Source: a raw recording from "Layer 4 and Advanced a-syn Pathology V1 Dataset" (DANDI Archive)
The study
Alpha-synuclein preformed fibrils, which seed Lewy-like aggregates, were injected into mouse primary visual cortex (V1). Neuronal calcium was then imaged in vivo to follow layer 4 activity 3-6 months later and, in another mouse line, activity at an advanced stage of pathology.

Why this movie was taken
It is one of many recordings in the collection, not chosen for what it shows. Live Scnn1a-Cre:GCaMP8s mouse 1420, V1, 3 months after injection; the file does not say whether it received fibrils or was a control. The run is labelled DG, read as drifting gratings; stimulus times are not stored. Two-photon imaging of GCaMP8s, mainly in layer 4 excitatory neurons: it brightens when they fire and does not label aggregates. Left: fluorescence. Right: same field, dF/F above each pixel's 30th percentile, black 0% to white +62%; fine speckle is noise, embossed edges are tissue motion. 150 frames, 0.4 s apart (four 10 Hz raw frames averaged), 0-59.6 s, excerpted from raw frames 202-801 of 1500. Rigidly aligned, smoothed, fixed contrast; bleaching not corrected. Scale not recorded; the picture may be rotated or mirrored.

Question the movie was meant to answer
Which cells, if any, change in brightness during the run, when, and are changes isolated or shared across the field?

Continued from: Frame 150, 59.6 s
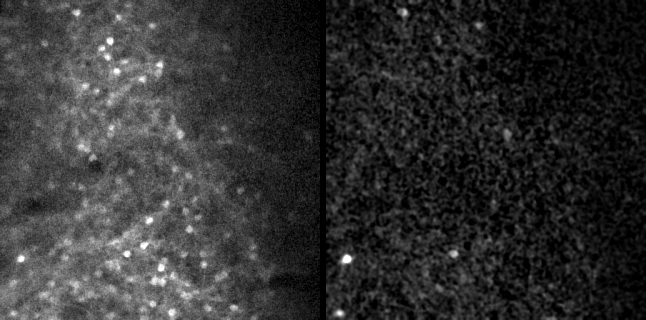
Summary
Layer 4 excitatory neurons receive thalamic visual input. When they spike, calcium entry brightens GCaMP8s in somata and surrounding neuropil. Most labelled neurons were near baseline at any moment, while small, changing sets became active. Brief events included a bright soma at 2.8-3.2 s, a neuron beyond the vessel-like gap at 4.4-5.2 s and two lower-edge cells together at 7.6-8.0 s. Longer signals came from a soma just above the lower group, active with pauses from 37.2 to about 52 s, and an upper-region soma active from 37.6 to 44.4 s. Several neurons fired more than once: one apart from the lower group at 31.2-33.2 s and again at 58.8-59.6 s, and a lower-group soma at 22.8, 35-36 and 56.0 s. The neuropil also rose and fell broadly, by up to 15-20%, for example at 4.4, 15.6, 22.8, 35.6 and 43.2 s. Common visual drive or arousal could cause this. One clear shift of the imaging plane, at 26.4-26.8 s, made somata drop out as neighbours appeared; smaller displacement occurred at 35.2-37.6 s.

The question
Mostly answered. Individual cells clearly change: the strongest cases outlast displacement or rise against a quiet background, notably at 4.4, 27.6, 31.2-32.0, 37.2-42.0 and 59.2-59.6 s. Changes are also shared. More cells are active when the neuropil is high (about nine of 120 candidate somata) than in lulls (about one), and at 43.2 s some two dozen are active together, well beyond chance overlap. Onsets within an episode are often staggered, and different cells take part each time. Most broad rises leave resting somata intact, and some favour the upper region (2.8, 18.0 s) or the lower (31.2, 55.6 s), which a uniform optical change would not produce. Only the cells seen at 26.4-26.8 s, and to a lesser degree 35.2-37.6 s, are confounded by displacement. The dim flank follows every rise and lull and so is no separate sign of focus. Stimulus responses, tuning and any effect of fibrils cannot be judged.

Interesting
1. The soma just above the lower group stays active across about 15 s, with pauses that match population lulls. This could reflect repeated preferred stimuli, a state-dependent input or unusual excitability; layer 2/3 neurons of somatosensory cortex are more active and more synchronous nine months after striatal fibril seeding (PMC8643497), but this animal's treatment is unknown. I am fairly sure the activity is prolonged, but not of its cause. Stimulus timestamps, repeated runs and cell-attached recording would test this.

2. Somatic firing clusters on neuropil rises, mostly without displacement. Gratings, running or arousal could drive both; in other work on mouse V1, neuropil fluctuations are far more coherent than those between cells (PMC5519560). Confidence in a shared neural component is moderate to high, because residual neuropil haze over the somata or a slow optical change could inflate it. Running and pupil records, with a calcium-insensitive red reference, could separate these.

3. Resting brightness poorly predicts activity: several bright somata change little, while an inconspicuous neuron apart from the lower group fires strongly twice. Expression, resting calcium or depth could differ. I am confident of the contrast, not its cause. A co-expressed red marker could normalise expression, and calcium lifetime imaging could measure resting calcium; if fibrils were given, matching cells to phospho-synuclein staining would test a link to aggregates.

